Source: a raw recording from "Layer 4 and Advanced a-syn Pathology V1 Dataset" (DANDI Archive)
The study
Alpha-synuclein preformed fibrils, which seed Lewy-like aggregates, were injected into mouse primary visual cortex (V1). Neuronal calcium was then imaged in vivo, in layer 4 (Scnn1a-Cre:GCaMP8s mice, 3-6 months after injection) and at a late stage (Thy1-jRGECO1a mice, 11-13 months).

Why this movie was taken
It is one of many recordings collected to follow V1 activity, and was not chosen for what it shows. It is a spontaneous run, with no visual stimulus listed, in live Thy1-jRGECO1a mouse 1215 at 11 months; the file does not say whether this mouse got fibrils or was a control. Two-photon imaging of jRGECO1a, a red calcium indicator in excitatory neurons; it brightens when they fire and does not label aggregates. Left: fluorescence, fixed contrast. Right: same field, dF/F above each pixel's 30th percentile in this clip, 0% (black) to +60% (white); fine speckle is noise, embossed edges are tissue motion. The clip covers 0-59.6 s, 150 frames 0.4 s apart, each averaging 4 raw frames (10 Hz; raw 592-1191 of 3000), which blurs fast events. Frames were rigidly aligned and smoothed in time and space. Scale and imaging depth are not given; the picture may be rotated or mirrored.

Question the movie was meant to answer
What spontaneous calcium activity, if any, occurs in this field, where and when?

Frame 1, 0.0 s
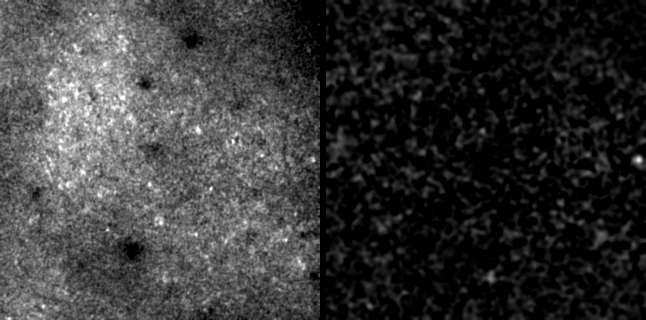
Excitatory neurons in the visual cortex of a living mouse are mostly quiet at this moment, with one small structure near the edge of the field well above its own baseline in dF/F. It coincides with a bright punctum in the fluorescence view, so it is probably a small soma or a dendrite cut in cross-section, caught during or after firing; a single frame cannot show its onset. Elsewhere dF/F stays near the noise.

When these neurons spike, voltage-gated channels admit calcium, which binds jRGECO1a and brightens it; the signal then decays over hundreds of milliseconds or longer as calcium is cleared, so it reports firing only indirectly. Most of the resting fluorescence forms a grainy mesh, probably neuropil of intermingled dendrites and axons, with few clear cell bodies. Some constant puncta may be indicator trapped in lysosomes, which is known for jRGECO1a in other work. The dark round gaps are probably blood vessels, which carry no indicator and absorb light.

With no visual stimulus listed, the run probes activity generated by cortical circuits and their ongoing inputs. In other models, synuclein aggregates disturb synapses and excitability, but this mouse's treatment is unknown and aggregates are unlabelled, so no activity here can be assigned to pathology.

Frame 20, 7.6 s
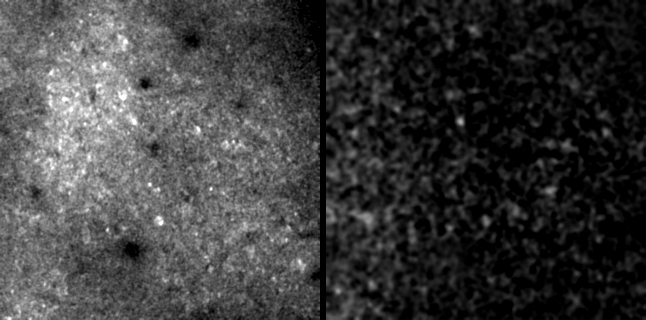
Single neurons fire here in turn, sometimes overlapping, rather than as a population. The edge structure active at the start is near baseline by about 1 s, so its signal was a transient. A compact profile in the brighter neuropil rises from 2.4 s, peaks near 4.0 s, dips at 4.8 s, then reaches a second, slightly higher peak at 5.6 s and is gone by 6.8 s, so it probably fired two bursts. A small rounded body in the dim tissue, a few cell widths from the largest probable vessel, rises from 5.2 s, peaks at 6.4 s, when it stands out in the fluorescence too, and is gone by 7.6 s. Their overlap around 5.6-6.0 s comes from different onsets, which argues against one shared volley. A fainter profile beyond the vessel is raised at 1.6-2.0 s and again near 6.0 s. Spike counts cannot be read.

By 7.6 s dF/F is weakly raised across one side of the field, as it was on the opposite side around 4.0-4.8 s. Puncta and vessels keep their pattern both times, so weak summed neuropil activity is more likely than a focal shift. A rounded body cut by the field margin is bright from 1.2 to 6.4 s in this steady tissue; it is probably a cell firing.

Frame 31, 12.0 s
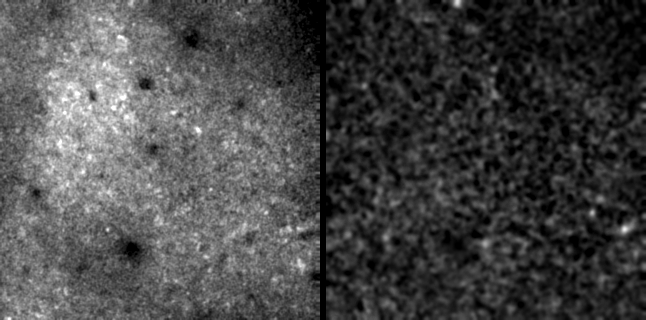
Individual excitatory neurons keep firing one by one. The body cut by the field margin, active earlier, is back near baseline at 7.6 s, bright again by 8.4 s, stays strong through 11.6 s and is weaker at 12.0 s, so it probably fired a fresh train of bursts. It is rounded in the fluorescence while the tissue is steady, which makes an alignment artefact unlikely. A small profile between two small vessels peaks at 8.0 s and is gone by 8.8 s. At a different edge, another profile rises by 9.2 s, peaks at 9.6-10.0 s and is nearly gone at 10.4 s. A rounded, ring-like cell near the margin body is faint at 9.6 s, strong in both views from 10.0 to 10.8 s and much weaker by 11.2 s, which fits a soma after a short burst. A weaker spot beside a small probable vessel at 11.2 s is too brief to call.

From 11.6 to 12.0 s dF/F rises diffusely. The pattern of puncta and cell bodies has begun to change, so tissue movement in depth, perhaps because the animal moved, probably contributes. The change is still slight for so broad a rise, however, so some real neuropil activity is possible but cannot be separated.

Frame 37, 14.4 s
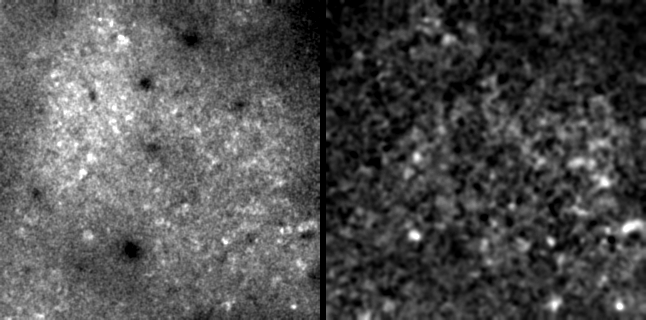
Single neurons keep firing in turn, now more densely in one part of the field. Two compact profiles rise together at 12.4 s and peak at 12.8 s; one fades by 13.2 s, while the other stays strong then and is weak at 13.6 s. Close neighbours follow, one at 13.6-14.0 s beside the first, another peaking at 14.0 s. A spot near the corner lasts from 13.2 to 14.4 s, which suggests a longer burst or slower calcium clearance. These are probably somata or dendrites, although a small depth shift could bring neighbouring structures into focus.

At 14.4 s a rounded body beside the largest vessel stands out in both views after a faint start at 14.0 s, probably the cell seen there at 6.4 s firing again.

The diffuse rise of 12.0 s has ebbed by 12.8-13.6 s, then returns at 14.4 s. A constant bright punctum also fades and a dark pit flanks the brightening edge structure, so motion may contribute and synchronous network activity is unproven.

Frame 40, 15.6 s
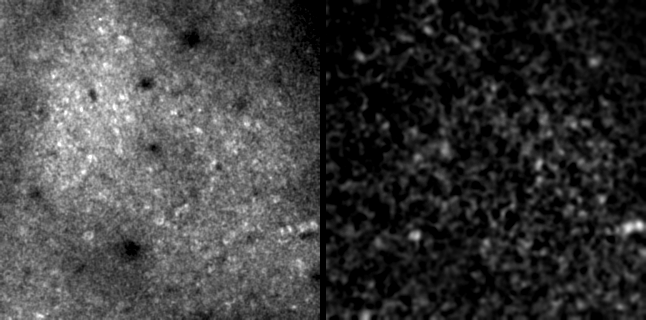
The field is returning to quiet: the diffuse dF/F rise persists at 14.8 s, drops by 15.2 s and is mostly gone at 15.6 s. The rounded cell beside the largest vessel stays strong through 15.2 s and is weaker at 15.6 s, as expected if firing has slowed or stopped and calcium is being cleared. It now looks faintly ring-like in the fluorescence, which supports a soma with its nucleus largely free of indicator.

Two neighbouring spots in the more active part of the field stand out at 14.8 s, persist at 15.2 s and fade by 15.6 s, probably brief firing in small profiles. The corner spot weakens at 14.8 s and is gone by 15.2 s.

The drop need not be all neuronal: a small vessel sharpens while bright puncta in the dense neuropil fade, so the focal plane probably shifted again. The edge structure remains bright, but its dark flank through 15.2 s means motion could contribute to its signal.

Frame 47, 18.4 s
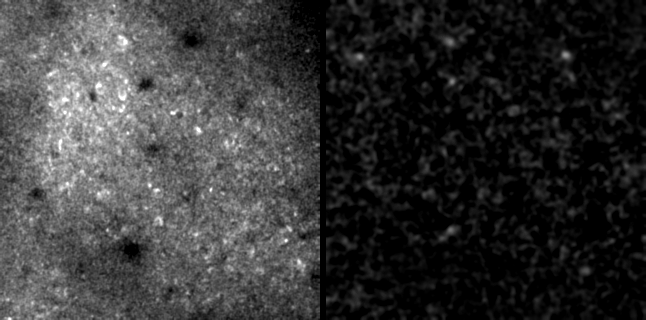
The local network settles towards quiet after a few more separate cells fire. A compact profile among the dimmer neuropil is barely raised at 15.6 s, strong at 16.0-16.4 s, weaker at 16.8 s and near baseline by 17.6 s. This fast rise and slower fall fit a short burst followed by calcium clearance, probably in a small soma or dendrite. Near another corner, a second profile climbs from about 16.0 s to a peak at 17.2 s and is only faint by 18.4 s; its longer signal suggests repeated spikes. A body cut by the field margin is bright from 16.4 to 17.2 s and fades by 18.0 s.

The edge structure and the rounded cell near the largest vessel both fade through 16.8 s and are gone or only a trace by 17.6 s. Reduced firing could explain this. The tissue is also returning towards its earlier pattern, with ring-like or curved profiles, probably somata, sharpening in the dense neuropil, so a change of depth could contribute. The sharper cells stay near baseline in dF/F, so their appearance is not evidence of firing. At 18.4 s a faint elongated signal appears close against the largest vessel, well apart from the rounded cell and too new to call.

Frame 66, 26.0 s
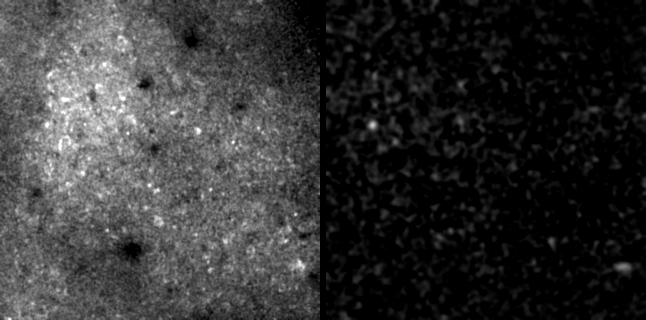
One neuron dominates this otherwise sparse interval. A compact profile lying against the largest vessel, only faint at 18.4 s, is strong by 19.2 s, dips slightly at 20.0 s, is brightest at 20.8-21.2 s when it stands out in the fluorescence, fades by 22.4 s, recovers slightly at 23.2 s and is gone by 24.4 s. It is not the cell active at 6.4 and 14.4 s, which sits about four cell widths farther from the vessel and stays dark here. Its signal stays above half its peak for about 4.5 s. In other Thy1-jRGECO1a mice the signal halves within about 0.2 s after a visual response (PMC6181368), so the cell probably fired several bursts, as its uneven course also suggests. Puncta and vessels keep their pattern throughout, so firing explains this signal much better than refocusing. Most of the field stays near baseline, which argues against a network-wide event.

Other activity is brief and scattered: a rounded profile near a corner at 19.6 s is gone by 20.8 s, and a blurred body in the dim tissue near the vessel is raised around 24.0-24.8 s, then fades. By 26.0 s a small profile in the dense neuropil and a constantly bright body near the opposite edge are raised.

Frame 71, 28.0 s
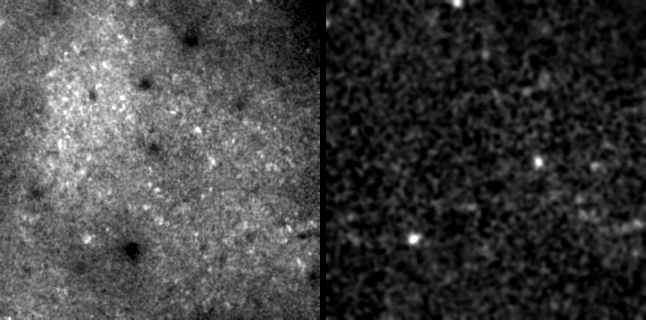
Separate neurons become active within about a second of each other, after the two profiles raised at 26.0 s return to baseline by 26.8 s. A rounded body beside the largest vessel is at baseline at 27.2 s, raised at 27.6 s and strong at 28.0 s, when it also stands out in the fluorescence. It is probably a soma in a fresh burst, perhaps the cell seen firing there before. Across the field, a second compact profile goes from faint to strong between 27.6 and 28.0 s. Their near overlap could reflect shared input, but two cells in one episode cannot separate that from chance.

A small spot at 26.8-27.2 s fades by 28.0 s, while a structure cut by the field edge keeps brightening from 26.8 s. The diffuse dF/F rise at 27.6-28.0 s comes as a small vessel and a ring-like soma blur, and a streak lines another vessel, so tissue movement probably contributes; the two compact signals far exceed it.

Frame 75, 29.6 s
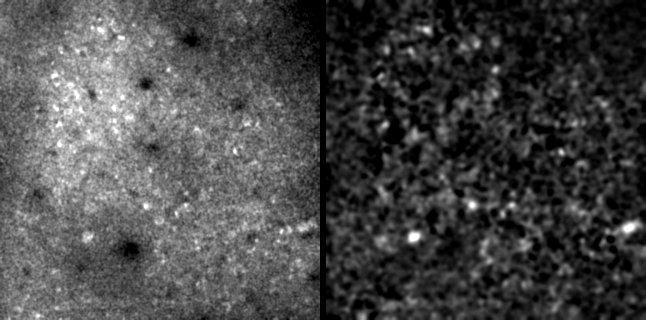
Neurons with overlapping onsets now part ways, which weakens the case for one shared input lasting through the episode. The profile across the field stays strong at 28.4 s, is faint at 28.8 s and is back at baseline by 29.2 s, as after a short burst. The rounded cell near the largest vessel dims somewhat through 28.4-28.8 s, then brightens again at 29.2-29.6 s. Renewed spiking would add calcium before the first load is cleared, though refocusing could contribute. The structure cut by the field edge weakens at 28.4 s and is nearly gone by 28.8 s, so it too was a transient.

A profile between those two cells climbs gradually from 28.4 to 29.6 s, and two close spots join it by 29.2 s, perhaps processes or small somata.

The diffuse rise at 29.2-29.6 s comes as ring-like bodies sharpen and puncta change across the neuropil, so the plane has probably shifted in depth. The streak along the vessel near the edge strengthens as that vessel's dark lumen fades; motion may explain it as well as a firing process.

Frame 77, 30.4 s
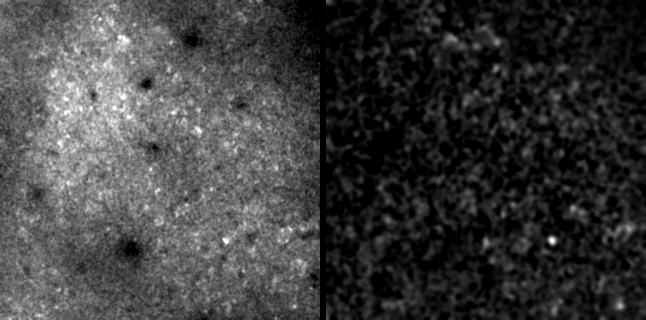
Firing appears to stop in several neurons at once as the raised signals across the field fall. The rounded cell near the largest vessel is strong at 29.6 s, clearly weaker at 30.0 s and at baseline by 30.4 s, and the profile between it and the far side of the field, with its close neighbours, follows the same course. Calcium clearance alone could do this: in other Thy1-jRGECO1a mice the signal halves within about 0.2 s after a visual response (PMC6181368). The cell's body also vanishes from the fluorescence, but it stands out there mainly when loaded with calcium, so its loss is not separate evidence of a focal shift. The earlier reading of renewed spiking at 29.2-29.6 s therefore remains possible.

The diffuse rise, by contrast, ebbs as puncta and a small vessel return towards their resting appearance, so movement probably contributes to it. A common end to a brief bout of arousal or movement could explain both, but behaviour was not shown.

The streak along the edge vessel fades but leaves a weak remnant. A new compact profile stands out in both views at 30.4 s, absent at 30.0 s. It could be a small soma or dendrite starting to fire, or a punctum brought into focus.

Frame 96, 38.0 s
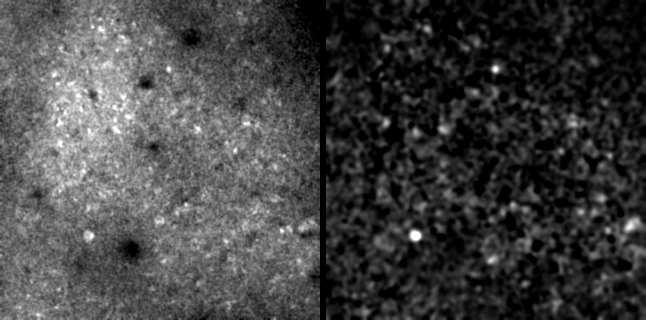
One rounded cell near the largest vessel fires repeatedly while brief activity comes and goes elsewhere. It is near baseline at 33.2 s, strong in both views at 34.0-34.4 s and much weaker by 35.6 s, while puncta and vessels keep their pattern, so this is calcium from a clear burst rather than movement. It brightens again at 36.4 s, dips at 37.2 s and is brightest at 38.0 s, as expected if further bursts reload the soma. From 36.8 s its signal slides by about half a cell width as the tissue changes, so the plane probably now cuts another part of the same cell, and refocusing could add to the last peak.

The compact profile of 30.4 s is gone by 31.2 s, when the whole field is near baseline. At 32.8 s a few neighbouring profiles and one in the dense neuropil are active together, perhaps sharing input, but soon fade.

At 36.0-36.4 s the background rises across the field together with scattered profiles and bodies cut by the margins, while the tissue pattern has changed only slightly; this could include real shared activity. It ebbs at 37.2 s. The second rise, around 38.0 s, comes with dark pits, changed puncta and a blurred small vessel, so movement probably contributes strongly.

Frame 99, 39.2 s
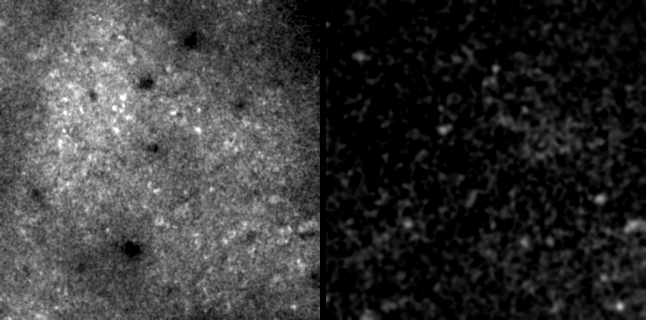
The activity seen at 38.0 s ends over about a second. The rounded cell near the largest vessel is still strong at 38.4 s, only a faint trace at 38.8 s and gone by 39.2 s. Calcium clearance after spiking stops is fast enough for this, and the same cell fell as steeply after 29.6 s. Its body also vanishes from the fluorescence, but it is conspicuous there mainly when calcium-loaded. Puncta in the dense neuropil sharpen in the same steps, however, so a change of depth could hasten the loss and the end of firing cannot be timed exactly. A weak spot at 38.8-39.2 s is slightly offset from the cell, so it is probably a neighbouring structure.

A compact profile across the field holds through 38.8 s, then is faint at 39.2 s. This later fall could mark the end of its own burst, although the diffuse dF/F drops in the same step. Near a corner, a small profile rises from 38.4 s and stays raised at 39.2 s, either firing or coming into focus. The streak along the edge vessel persists.

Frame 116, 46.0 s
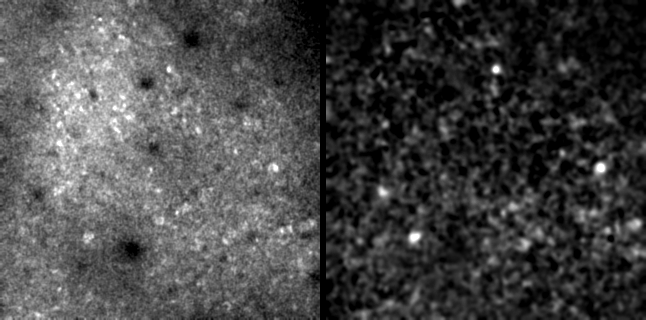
Single neurons again fire in turn until about 45.6 s, when four compact profiles become active together. First, a profile across the field from the largest vessel is bright at 39.6-40.0 s, weaker at 40.4 s and gone by 40.8 s; the tissue is close to its resting pattern, so this fits a short burst and clearance. A profile in the dim tissue near the opposite edge peaks at 40.8 s. Another, across the largest vessel, is active at 41.6-42.4 s and gone soon after. A rounded, faintly ring-like body in the dense neuropil, bright in the fluorescence throughout, rises from 42.4 s to a peak at 43.6 s and is near baseline by 44.8 s, as expected of a soma after a burst.

The cell near the largest vessel is raised by 44.8 s, against a quiet background, and strong at 45.6-46.0 s, probably in another burst. A profile near the small upper vessels follows the same course, while two others, one in the dimmer tissue, appear at 45.6 s and strengthen at 46.0 s. Staggered onsets argue against one synchronous volley, though shared input remains possible.

The diffuse rise at 46.0 s comes with dark pits and blurred small vessels, so movement probably contributes. The edge-vessel streak returns with it, which favours motion over a firing process.

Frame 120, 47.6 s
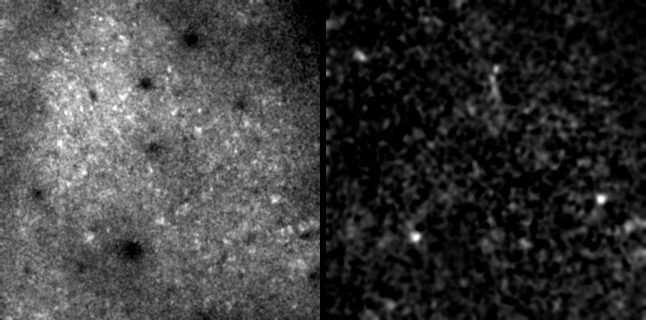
The four neurons active together at 46.0 s separate quickly, so their overlap was brief rather than a sustained network state. The profile in the dimmer tissue is back near the noise by 46.4 s, and the one across the field from the largest vessel weakens then and is gone by 46.8 s. A small profile turns on at 46.4 s, is sharp in both views at 46.8 s and nearly gone at 47.2 s, which fits brief firing or a punctum crossing the focal plane.

The cell beside the largest vessel weakens through 46.8 s but brightens again by 47.6 s as the diffuse dF/F falls. This suggests renewed spiking, although its blurrier body means focus has changed.

Two other profiles rise by 47.6 s, the stronger a separate structure near the cell that faded earlier. Below the fading spot near the small upper vessels, a thin streak persists, perhaps a calcium-filled dendrite; refocusing could also expose it.

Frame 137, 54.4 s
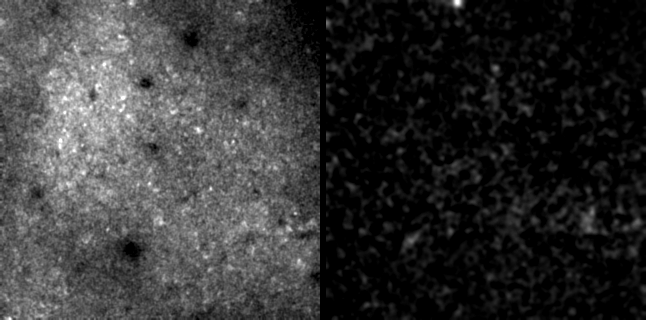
Single neurons keep firing briefly in turn, and the clearest is the profile across the field from the largest vessel, at the place active at 39.6-40.0 s. It is strong from 47.6 to 49.2 s, brightest at 48.0 s, when its ring-like outline supports a soma, and near baseline by 50.0 s. Other ring-like cells remain sharp in the dense neuropil through this fall, so calcium clearance after a burst explains it better than a focal shift. The rounded cell near the largest vessel loses its signal by 48.8 s as the tissue returns to its resting pattern, so when it stopped firing is uncertain.

A rounded profile bordering the dense neuropil is raised at 50.4-51.6 s and gone by 52.0 s. At 53.2-53.6 s the profile lying against the largest vessel, which dominated around 20.8 s, is active again with two others, one beyond that vessel, and all fade by 54.4 s. The tissue is steady, so these are probably real bursts; shared input or chance could explain their overlap.

Bodies cut by the field margins are bright at 50.4-51.6 s, more weakly at 52.0 s, and again at 53.2-54.4 s. The rest of the field stays near quiet.

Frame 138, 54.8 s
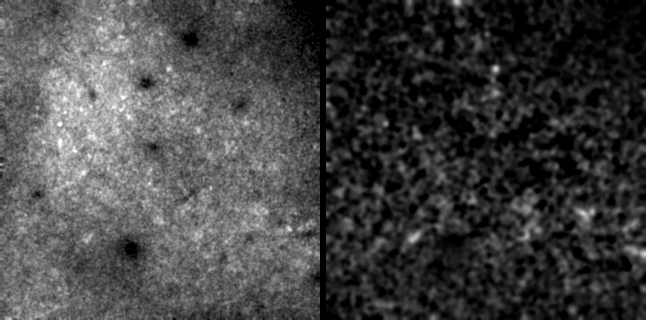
The elongated profile beside the largest vessel, faintly raised at 54.4 s, is clearly stronger at 54.8 s, with a blurred body at the same place in the fluorescence. It is probably the soma seen firing there repeatedly, now starting another burst, but one step cannot separate calcium entry from refocusing. A small profile near the upper vessels also goes from faint to compact and stands out in both views, so it could be firing or moving into the plane. The structure cut by the field edge, brightest at 54.4 s, falls sharply, either ending a transient or shifting out of view.

Diffuse dF/F rises across most of the neuropil at once, but a thin dark vessel segment sharpens, a bright punctum nearly vanishes and the edge-vessel streak returns. Tissue movement therefore probably contributes, and the streak again tracks motion better than firing. Synchronous network activity remains unproven.

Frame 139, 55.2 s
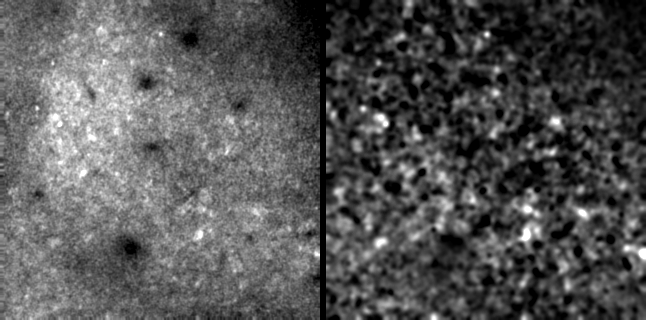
The tissue moves strongly, and that movement probably accounts for most of the field-wide rise. dF/F brightens across almost all the neuropil in one step, but dark pits open among the bright spots, a small vessel in the dense neuropil becomes an elongated profile and many puncta are replaced by others; the tissue has changed more than in any earlier episode. Real neuropil calcium entry could be hidden within this rise but cannot be separated from it.

The elongated profile near the largest vessel keeps the signal it gained at 54.8 s, although it stands out less against the brighter surroundings. A burst starting at 54.8 s therefore remains possible, but with the plane changing it is not established. A compact spot farther from the vessel appears now and is probably a different structure.

A rounded body across from that vessel, faint at 54.8 s, is now strong in both views, and two neighbours brighten in the same step. They are candidates for firing, though refocusing could explain them equally well. The small profile near the upper vessels changes little, while a cluster in the dense neuropil brightens along with its puncta, which favours refocusing there.

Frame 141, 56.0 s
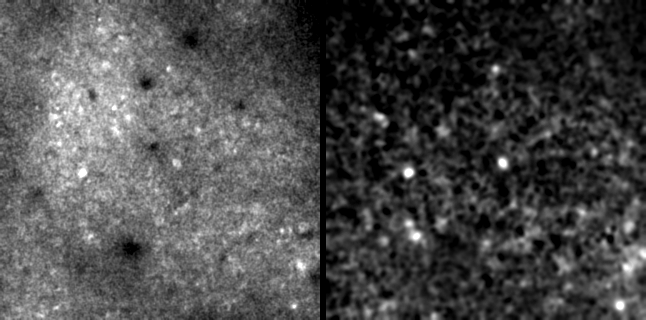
A few neurons stand out as the field-wide rise, at its height through 55.6 s, begins to fall. The clearest is a profile near the middle of the field: weakly raised at 55.2 s, strong at 55.6 s and brighter still in both views at 56.0 s, after most of the surrounding brightness has started to drop. That separate course favours a burst, although the plane is still moving. A compact profile bordering the dense neuropil is already raised at 55.2 s, strong at 55.6 s and stays strong at 56.0 s. Its body is bright even at rest, and calcium entry in a small soma is likely, but refocusing could add to it.

A close pair near the largest vessel strengthens through 55.6-56.0 s. The lower member is at the place of the cell that fired there repeatedly, and is probably in another burst. The plane shifts in the same steps: diffuse dF/F falls across the neuropil, puncta are replaced and a small vessel changes from elongated to rounder. This clouds the new spots near one corner.

The rounded body across from the largest vessel is still strong at 55.6 s and weak at 56.0 s, together with a neighbour that appeared with it, so a passage through focus is at least as likely as a short burst.

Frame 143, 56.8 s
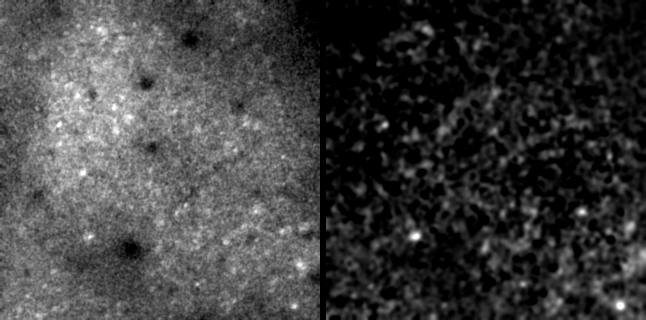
Two of the active neurons return towards baseline while a third stays loaded with calcium, so their shared activity was brief. The profile near the middle of the field is still strong at 56.4 s and near the noise by 56.8 s, and the one bordering the dense neuropil weakens over the same steps. This stepwise fall fits calcium clearance after short bursts. For the second, a dimmer spot remains in place in the fluorescence, which supports that reading. The tissue is also shifting again by 56.8 s, however, with puncta blurred or replaced over much of the field, so a change of depth could contribute to both.

Near the largest vessel, the upper member of the pair fades to a trace while the lower stays strong through 56.8 s. Their different courses suggest separate structures, and the lower one probably kept firing, because it holds its brightness far longer than jRGECO1a needs to decay. A corner spot also persists, possibly held bright by focus.

Diffuse dF/F sinks further even as the tissue pattern departs again from rest, so displacement alone does not set how bright the neuropil appears. There is no sign of a network-wide event here. One small new spot at 56.8 s is too recent to call.

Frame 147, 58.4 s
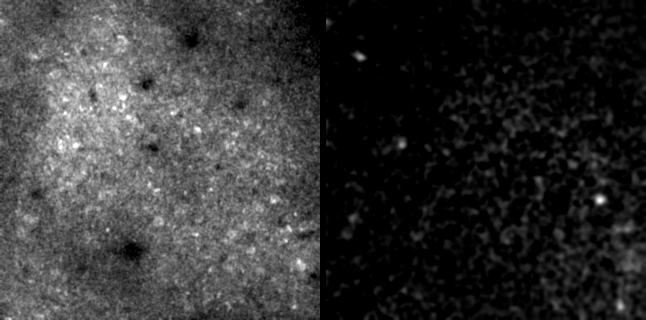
Single neurons again take over from one another as the field quietens. The rounded cell near the largest vessel stays strong through 57.6 s, is about half as bright at 58.0 s and gone by 58.4 s. This pace fits calcium clearance after spiking stops, as in its earlier falls. Ring-like cells and small vessels sharpen in the same steps as the tissue returns to its resting pattern, so a change of depth may contribute, and the end of firing cannot be timed exactly.

A rounded profile near the field edge, on the far side of that cell from the vessel, turns on at 57.6 s, holds at 58.0 s and is faint at 58.4 s. Its ring-like body remains visible as its dF/F falls, which favours a soma clearing calcium after a short burst. Across the field, the profile active at 39.6-40.0 and 47.6-49.2 s is faint at 58.0 s and strong in both views at 58.4 s, so it is probably starting another burst, though it could be coming into focus. A spot in the dense neuropil runs the other way, raised at 58.0 s and weaker at 58.4 s.

Diffuse dF/F falls from 58.0 s, with no sign of a network-wide event.

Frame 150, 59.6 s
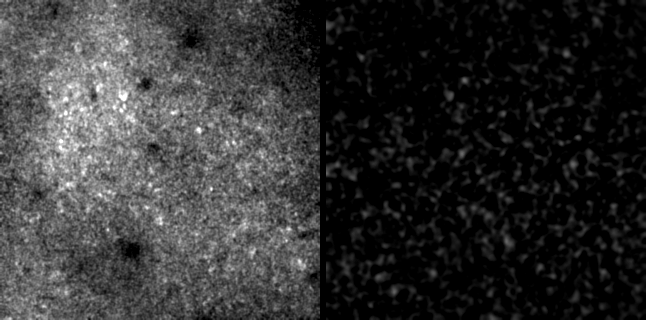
The field ends almost silent as the last few active neurons return to baseline. The profile across the field from the largest vessel, strong at 58.4 s, weakens by 58.8 s and is lost by 59.2 s. The tissue has settled back to its resting pattern through these steps, so calcium clearance after a short burst explains the fall better than a depth shift. A profile near a corner fades over the same steps. The dense-neuropil spot is gone by 58.8 s, too brief to assign to firing or focus.

A weak spot at 58.8-59.2 s and a rounded body in the dense neuropil at 59.2 s follow. The body was already visible in the fluorescence, so its small rise may be calcium or sharper focus. Neither clears the noise convincingly at 59.6 s, when the speckle is coarser.

Across this minute, the best-supported activity is staggered bursts in single cells. The clearest are the profile against the largest vessel at 19-23 s, the rounded cell farther from that vessel and the ring-like soma across the field, each of which fired more than once; synchronous network activity was never established.

